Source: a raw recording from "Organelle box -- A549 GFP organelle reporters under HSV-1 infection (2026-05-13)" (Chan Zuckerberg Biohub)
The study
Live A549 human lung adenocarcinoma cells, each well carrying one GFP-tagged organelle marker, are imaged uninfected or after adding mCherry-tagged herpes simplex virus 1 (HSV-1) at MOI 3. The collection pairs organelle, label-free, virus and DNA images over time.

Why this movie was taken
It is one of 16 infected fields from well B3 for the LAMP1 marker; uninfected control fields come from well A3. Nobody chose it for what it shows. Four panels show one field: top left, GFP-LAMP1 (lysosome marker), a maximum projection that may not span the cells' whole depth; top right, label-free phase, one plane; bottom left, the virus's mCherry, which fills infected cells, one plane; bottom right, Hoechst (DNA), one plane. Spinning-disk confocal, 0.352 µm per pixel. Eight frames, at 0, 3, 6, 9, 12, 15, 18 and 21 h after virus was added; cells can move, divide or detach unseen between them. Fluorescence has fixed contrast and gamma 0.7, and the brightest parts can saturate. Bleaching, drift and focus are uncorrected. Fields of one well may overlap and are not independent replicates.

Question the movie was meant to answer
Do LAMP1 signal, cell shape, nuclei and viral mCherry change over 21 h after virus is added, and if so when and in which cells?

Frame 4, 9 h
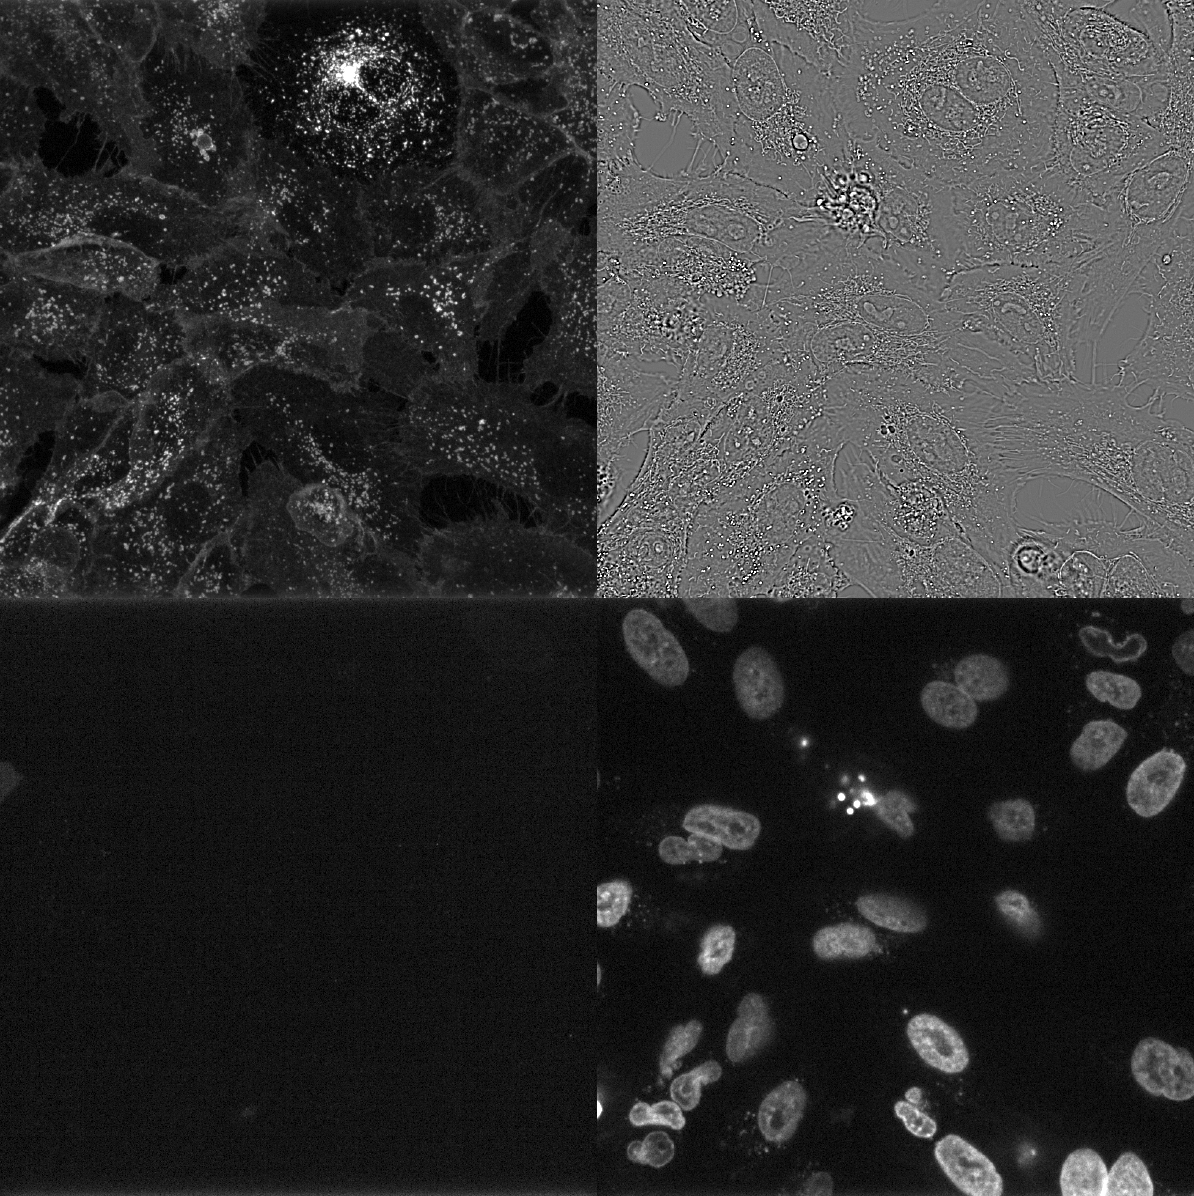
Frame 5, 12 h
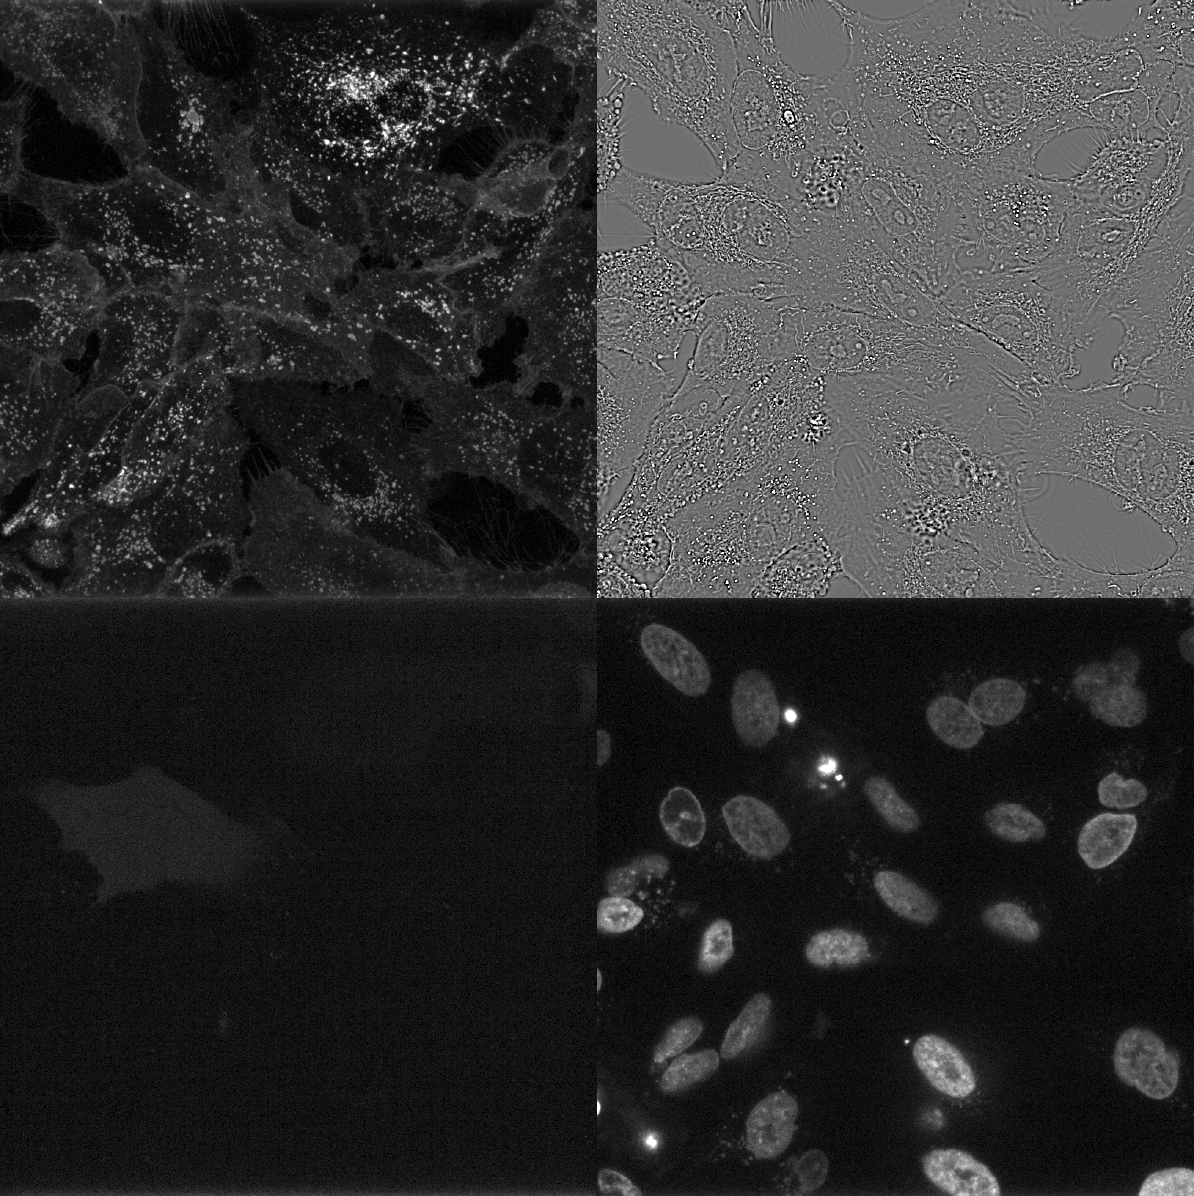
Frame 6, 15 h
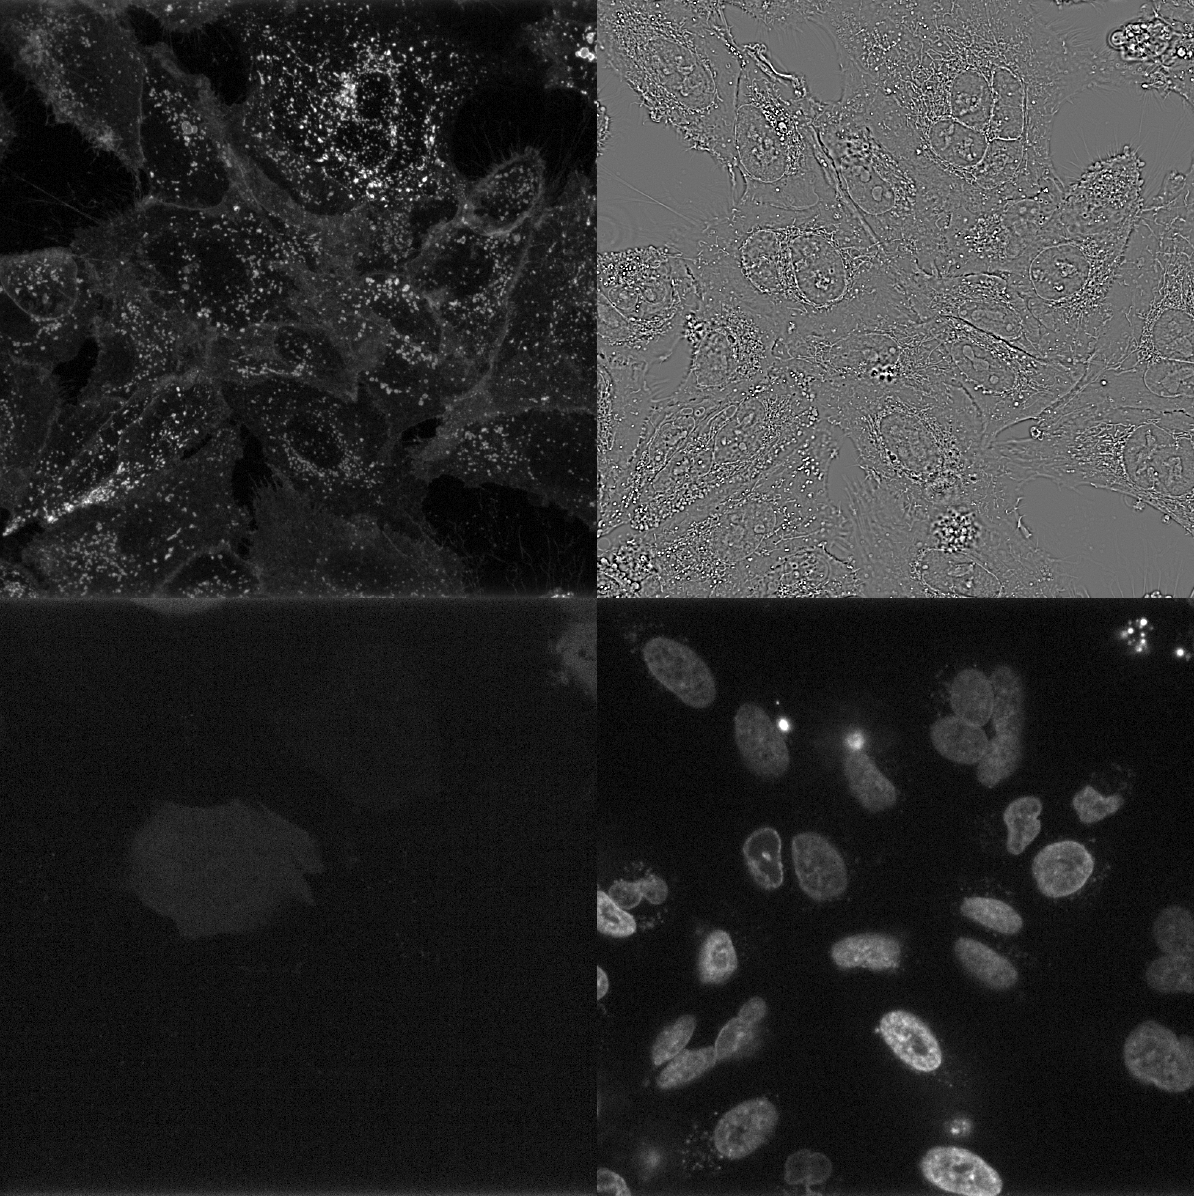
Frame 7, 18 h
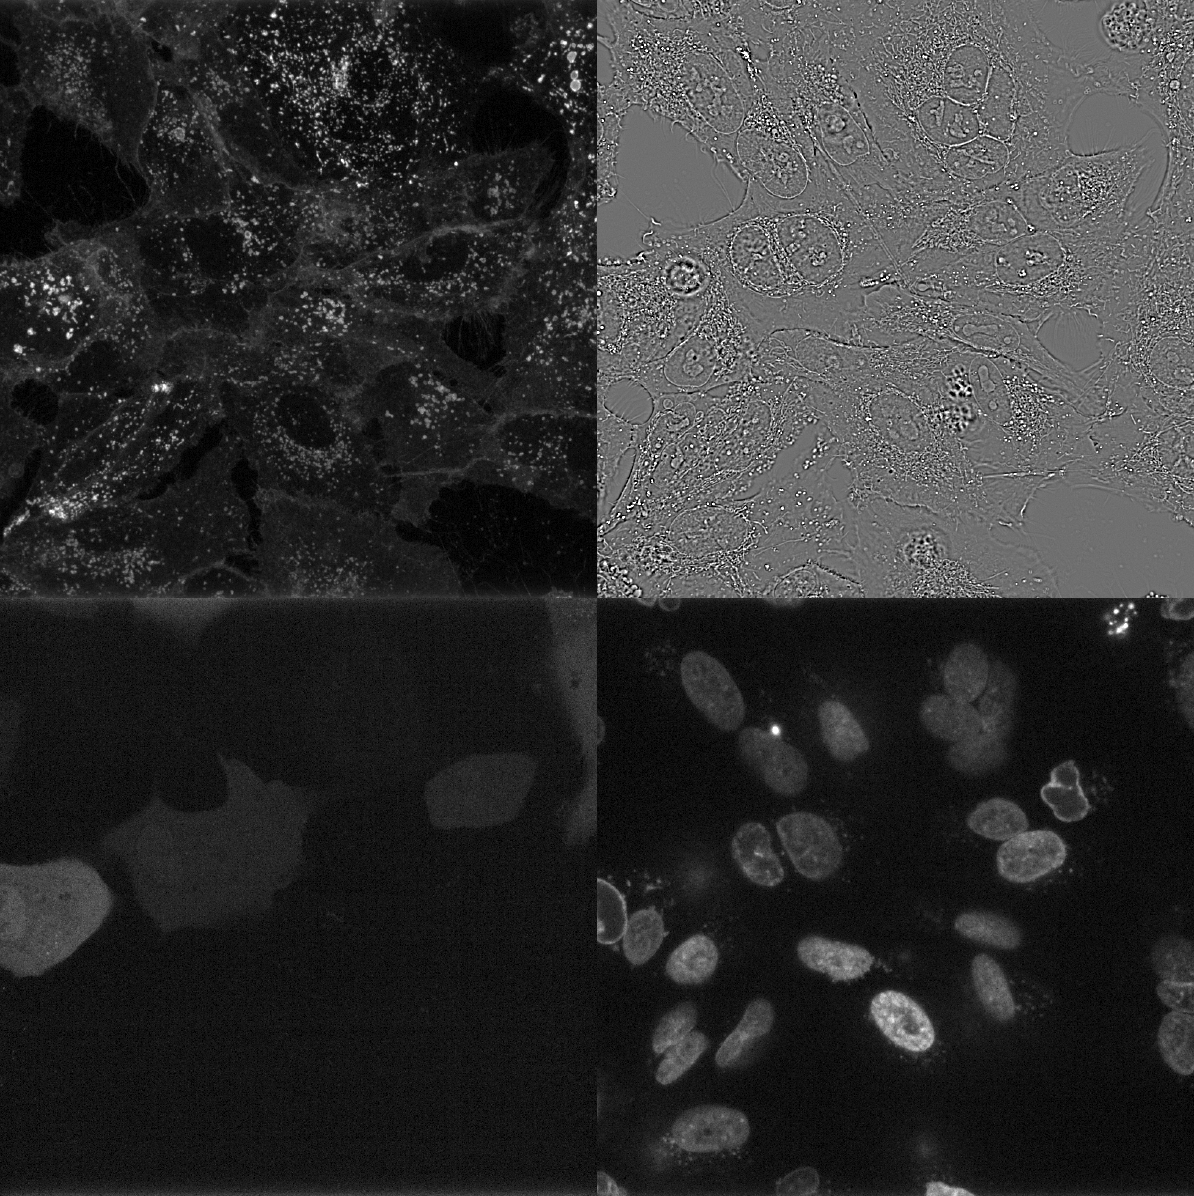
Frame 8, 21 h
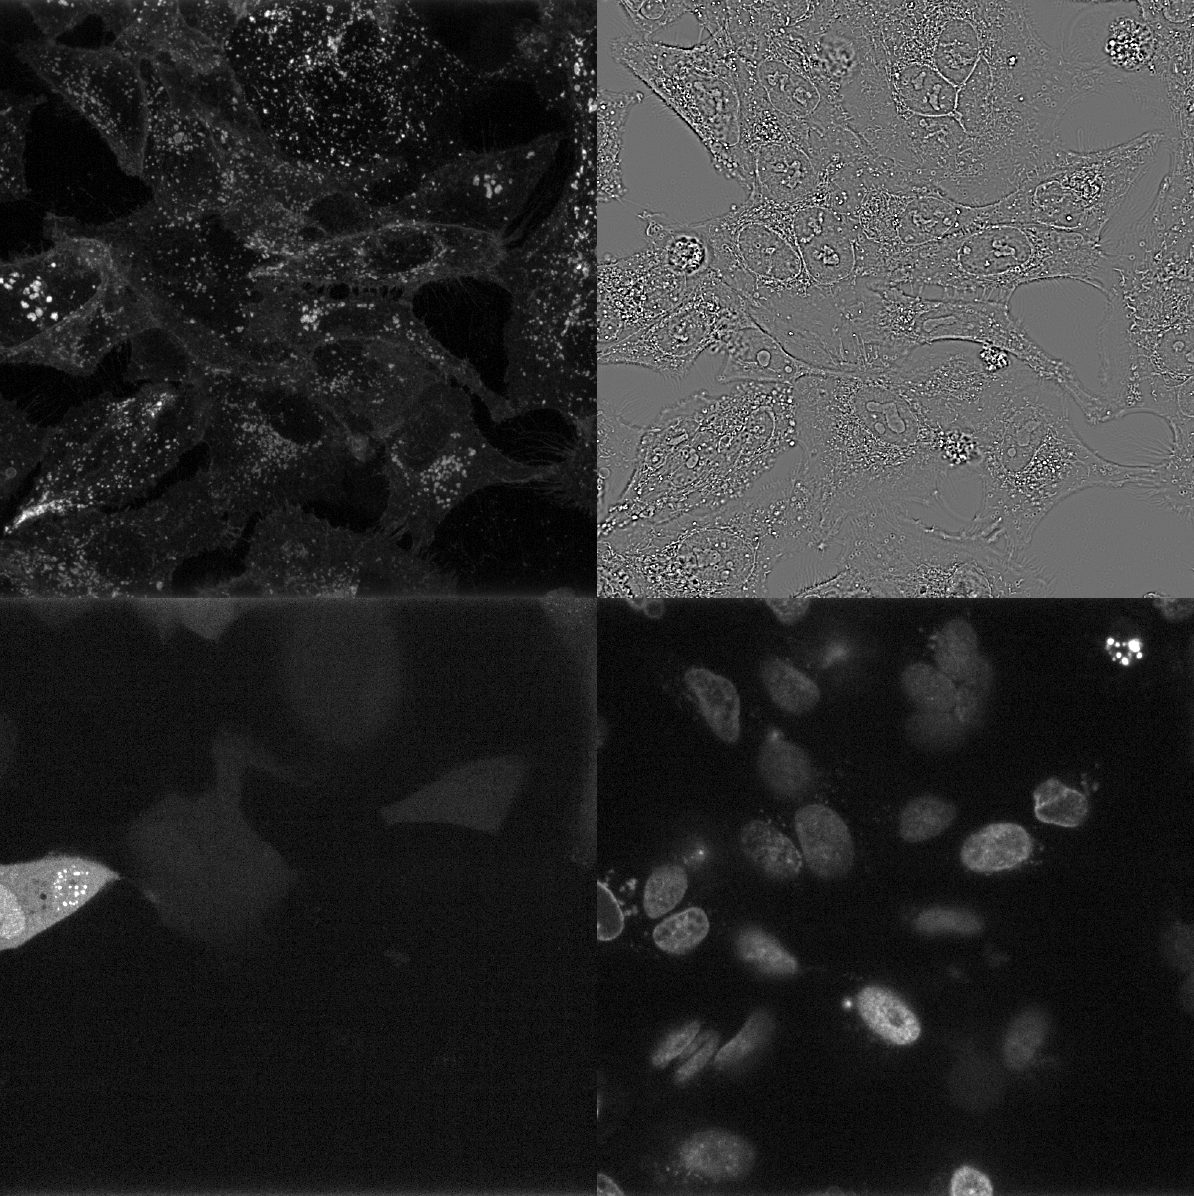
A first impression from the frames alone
Hollowed nuclei seem to regain internal DNA signal in living cells. Seen: the first host's nucleus is a thin DNA rim at 12 and 15 h, has more internal signal at 18 h, and is filled with mottled signal at 21 h. The right-of-centre nucleus is textured at 15 h, rim-only at 18 h and partly refilled with crease-like lines at 21 h. Its partner in the first host does not become hollow at any of these times. Two cells hollowing and refilling at different times make one common focus shift less likely, although single-plane imaging and rotation remain open. Inference: replication compartments may fill with Hoechst-binding viral DNA, chromatin may flow back as compartments shrink, or the nucleus may collapse so rim folds cross the plane.

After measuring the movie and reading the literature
Hollow infected nuclei "refill", perhaps by slice position
In one single-slice movie, two virus-infected cell nuclei whose centres had lost DNA signal later show some again, and the slice passing nearer the DNA-rich shell is the likelier cause but is not proven.

The cause of this observation cannot be settled from the data: Hoechst was recorded in one plane, and the test that matters, a z-stack with separate host and viral DNA labels, does not exist here.

Herpes simplex virus 1 builds replication compartments that push host chromatin to the nuclear edge (established). A mid-height slice then shows a DNA rim around a dark centre. Strong hollowing appears in all four infected fields opened, from one well, and in neither of two uninfected fields.

What is seen: in this field 2 of 2 usable hollow nuclei regain central signal. The first host's left nucleus goes from a sharp rim at 12-15 h to mottled and rimless at 21 h; its partner never hollows. The lobed nucleus hollows by 18 h, as mCherry appears, and partly refills by 21 h with creases. In the other three infected fields only 1 of 10 hollow nuclei, or 1 of 19 three-hour steps, clearly refills. It looks hollow again 3 h later, though crowding makes its identity only probable. One further nucleus becomes mottled along one side, then mostly clears. Refilling is therefore uncommon outside this field.

Single-plane sampling alone could have produced it. If the slice leaves the equator, or the nucleus tilts or folds, shell chromatin fills the image. Over 15-21 h the first host's rim fades as its core brightens, as a model shell does when sliced 1 µm further off centre. Edge sharpness also fell in all three refilling nuclei, while stay-hollow nuclei mostly kept it, with overlap. Different nuclei can do this at different times, so the reader's asynchrony argument excludes only a shared focus shift. There was indeed none at 15-18 h, and a mild one at 18-21 h.

Evidence against my reading: a model in which DNA really returns fits the first host's 15-18 h step and the lobed step about as well or better. Both gain summed signal (+20%, +13%), as does the third nucleus (+30%), whereas a plane shift in the model conserves it. Stay-hollow nuclei vary similarly, and the first host's gain is gone by 21 h, so this is weak but real. Viral DNA filling is less likely because nuclei with much higher mCherry keep dark centres.

The nearest opened paper, PMC6832731, reports progressive marginalisation and, in the passages read, no reversal. What remains new is only an apparent reversal in 3 of 12 hollow nuclei.

Verdict: the observation is real in two nuclei and its cause untested. I give slice geometry about 60%, chromatin return 18%, viral DNA 10%, and a true shape collapse or other causes the rest.

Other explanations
1. Real return or dispersal of host chromatin as replication compartments shrink (about 18%). For: summed signal rises 20%, 13% and 30% in the three refilling steps, as the DNA-return model predicts; the first host's flat mCherry would fit a stalled infection. Against: only 1 of 10 hollow nuclei elsewhere clearly does it, and that one is hollow again 3 h later; the first host's sum is back at 216k by 21 h.
2. Viral DNA filling the compartment and binding Hoechst (about 10%). For: core rises while the rim is kept in the lobed nucleus. Against: nuclei with mCherry near 300 keep cores of 49 to 53 and 93 to 93 from 18 to 21 h in B3_7 and B3_11.
3. True collapse or wrinkling of the nucleus (about 7%, apart from plane position). For: creases. Against: area x1.17 and x1.07, no shrinkage.
4. Field-wide focus shift or bleaching alone (below 5%): contributes at most at 18-21 h.
5. Mistaken identity: low for the first host; modest for the lobed nucleus, which has a lobed neighbour at 15 h.

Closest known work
Nearest: PMC6832731 (passages opened), live Hoechst and EYFP-ICP4 imaging in Vero cells at MOI 5. Same: chromatin moves to the rim as the compartment grows. Differs: progressive, with the compartment staying enlarged to 20 h in tomography; no refilling in the passages read.
PMC8673650 (opened), spinning-disk Hoechst in Vero cells at 4, 8, 12 h. Same: the DNA-poor centre is mostly replication compartment; Hoechst and H2B segmentations overlap (Dice 0.79-0.88). Differs: from 8 to 12 h the signal moves slightly towards the border; planes were chosen near the nuclear centre.
PMC13757682 (2026 review, passages opened): marginalisation with channels; no reversal in the passages read.
PMC5378911 and PMC5473834: abstracts only; gaps in peripheral chromatin late in infection.
Left as new: only the apparent reversal in 3 of 12 hollow nuclei, cause untested.

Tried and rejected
- Field-wide defocus as sole cause: rejected at 15-18 h (sharpness x0.99); possible contributor at 18-21 h (x0.90).
- Using the shell model as a discriminator: failed; plane shift and DNA return both lower HI.
- Of 27 flagged starts (HI above 1.8), viewing each pair left 22 usable steps from 12 nuclei. Excluded: one debris cluster, two nuclei lost, one wrong match (B3_14, 2.25 to 1.10), one doubtful match. B3_7's fall from 2.53 to 1.29 is a merge with a neighbour and the nucleus is still hollow.
- Bleaching lowers signal and cannot add core signal. Measured values lie well below the display ceiling.
- Controls reach HI 1.70 (A3_4) and 1.77 (A3_8) as isolated values; every infected field exceeds 2.4.
- LAMP1 and phase could not fix the Hoechst plane's height.
- The first script failed for lack of a library.

